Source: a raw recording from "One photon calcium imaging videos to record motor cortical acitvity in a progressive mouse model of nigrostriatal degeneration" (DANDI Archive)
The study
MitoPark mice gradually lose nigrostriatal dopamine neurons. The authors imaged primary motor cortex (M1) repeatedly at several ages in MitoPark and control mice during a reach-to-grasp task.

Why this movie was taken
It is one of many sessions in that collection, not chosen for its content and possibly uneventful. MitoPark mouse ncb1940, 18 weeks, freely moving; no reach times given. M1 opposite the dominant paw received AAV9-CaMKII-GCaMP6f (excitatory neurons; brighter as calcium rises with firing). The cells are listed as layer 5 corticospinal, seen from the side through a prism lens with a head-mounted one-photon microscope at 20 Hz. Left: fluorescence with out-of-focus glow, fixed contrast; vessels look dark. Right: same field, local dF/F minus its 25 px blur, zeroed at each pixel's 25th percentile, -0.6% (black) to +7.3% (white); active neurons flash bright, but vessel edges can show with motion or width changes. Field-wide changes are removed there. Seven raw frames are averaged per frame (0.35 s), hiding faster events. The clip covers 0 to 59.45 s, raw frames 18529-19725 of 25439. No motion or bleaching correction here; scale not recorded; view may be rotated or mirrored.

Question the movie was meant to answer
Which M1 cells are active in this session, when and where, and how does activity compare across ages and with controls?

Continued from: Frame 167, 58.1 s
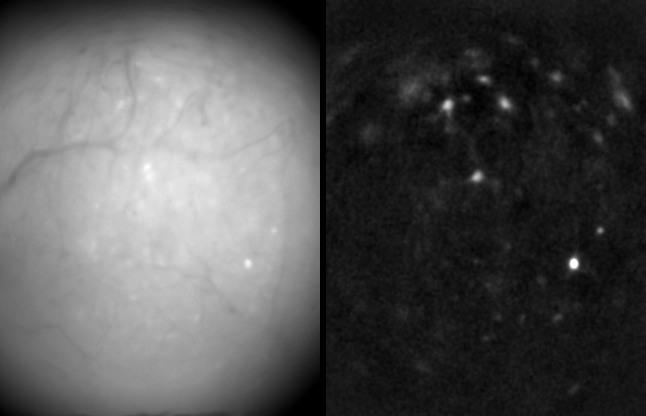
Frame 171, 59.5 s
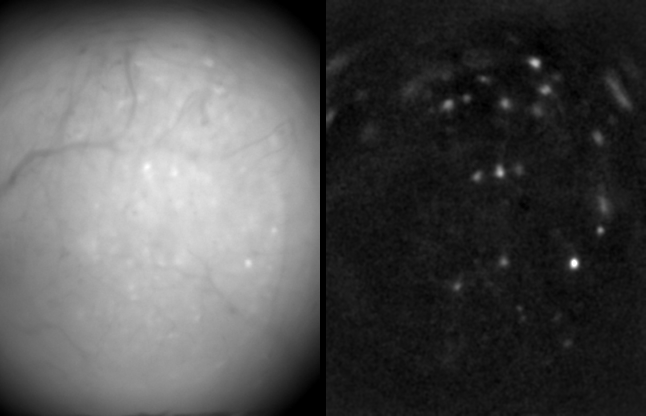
Firing passes from the mid-field pyramidal cell to a row of neurons beside it, while new superficial cells ignite and the flank neuron's long burst begins to ease. The pyramidal cell's faint apical line is nearly lost by 58.8–59.5 s, but its soma dims more gradually and is still weakly active at 59.5 s. This dendrite-before-soma fading resembles earlier bursts, though so faint a line could also sink below detection. Its neighbour appears at 58.8 s and overtakes it by 59.5 s, also brightening in raw fluorescence. A third, fainter source joins from 59.1 s, so these neurons probably start bursts at staggered times.

One superficial soma strengthens from 58.4 s and another from 59.1 s, while the superficial cell with the tail fades. The flank neuron remains bright but shrinks slightly and dims in raw fluorescence, suggesting slower spiking. Small deep sources reappear weakly.

The clip thus ends as it began, with sparse, shifting firing in M1. Without reach times or comparison sessions, this pattern cannot be linked to movement, age or dopamine loss.

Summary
Layer 5 pyramidal neurons carry M1's output, and here they are listed as corticospinal. Spikes let calcium in and GCaMP6f brightens; calcium clearance then dims it over a second or so, so glows lasting several seconds probably mean continued spiking. Throughout the minute, firing was sparse and moved between cells. About half a dozen neurons were active at 0 s. The strongest of them, in mid-field, kept firing in renewed bursts for about 14 s, restarting near 4.9 and 12.9 s; a neuron below it lit its dendrites near 9 s. Activity ebbed by 15.4 s, then several cells burst at 16–17.5 s. A cell at the bright-resting spot fired long bouts around 32–35 s and 37–42 s. A pyramidal neuron lit its soma and branches at 35.3 s, and three deep cells joined briefly near 38 s. The busiest stretch ran from about 46 to 53 s, when flank, superficial and deep neurons overlapped and roughly 13 clear sources were active at once, against 5 to 9 for most of the clip. One flank neuron dominated from 56.7 s and was easing by 59.5 s. Some onsets coincided, but across the minute they clustered no more than chance predicts, so common drive is possible rather than shown; many endings were cell-specific.

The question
Partly. The movie shows which visible neurons were active, where and when: scattered cells at 0.0 s, weak activity at 15.4 s, mid-field neurons at 35.3 s, deep and flank groups at 50.4 s, and flank plus superficial cells at 59.5 s. Depth assumes the pia is up, as the dendrites suggest; which side is medial is unknown. Compact sources that also brighten in raw fluorescence are the most secure; blurred rim patches and flashes during tissue movement are not. Averaging hides fast timing, and dF/F cannot give spike counts. The movie does not answer the comparison across ages or with controls: it is one minute from one MitoPark mouse at 18 weeks, without reach times. A clip of the same mouse at 20 weeks looked similarly sparse, and one 18-week control showed fewer sources but a much blurrier field, so neither supports a conclusion. Nothing here can be attributed to dopamine loss.

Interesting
1. Dendrites lose calcium signal before their somata (clearest about 9–10.5 and 35–37 s, weaker at 48–50 and 58–59 s). Normalised to peak, the 9 s dendrite fell to about 40% while its soma kept about 80%, and the 36 s one to about 25% against 60%, so detection limits alone do not explain it. Thin dendrites may clear calcium faster, or later spikes may invade them less. The pattern is fairly sure, the cause is not. Two-photon imaging of soma and dendrite during known spike trains would separate these.

2. Deep neurons sometimes start close together and stop separately. Near 50 s two touching cells outlasted their companions, whereas the three cells near 38 s fell together. The deep onset cluster near 49–50 s was the tightest, but only borderline against shuffled onsets. Motion correction, source separation and alignment to behaviour video over a longer recording would test for shared input.

3. The brightest-resting spot hides several neurons. Activity there was centred on its superficial side near 17 s, almost on it at 26–45 s, and on its deeper side near 42–46 and 58 s, so at least two and probably three touching cells took turns. The displacement is sure; whether the high-resting soma itself fired is open. Its brightness may mean high GCaMP expression, perhaps with nuclear filling and altered calcium handling (PMC9699699). Source separation, then histology, would tell.

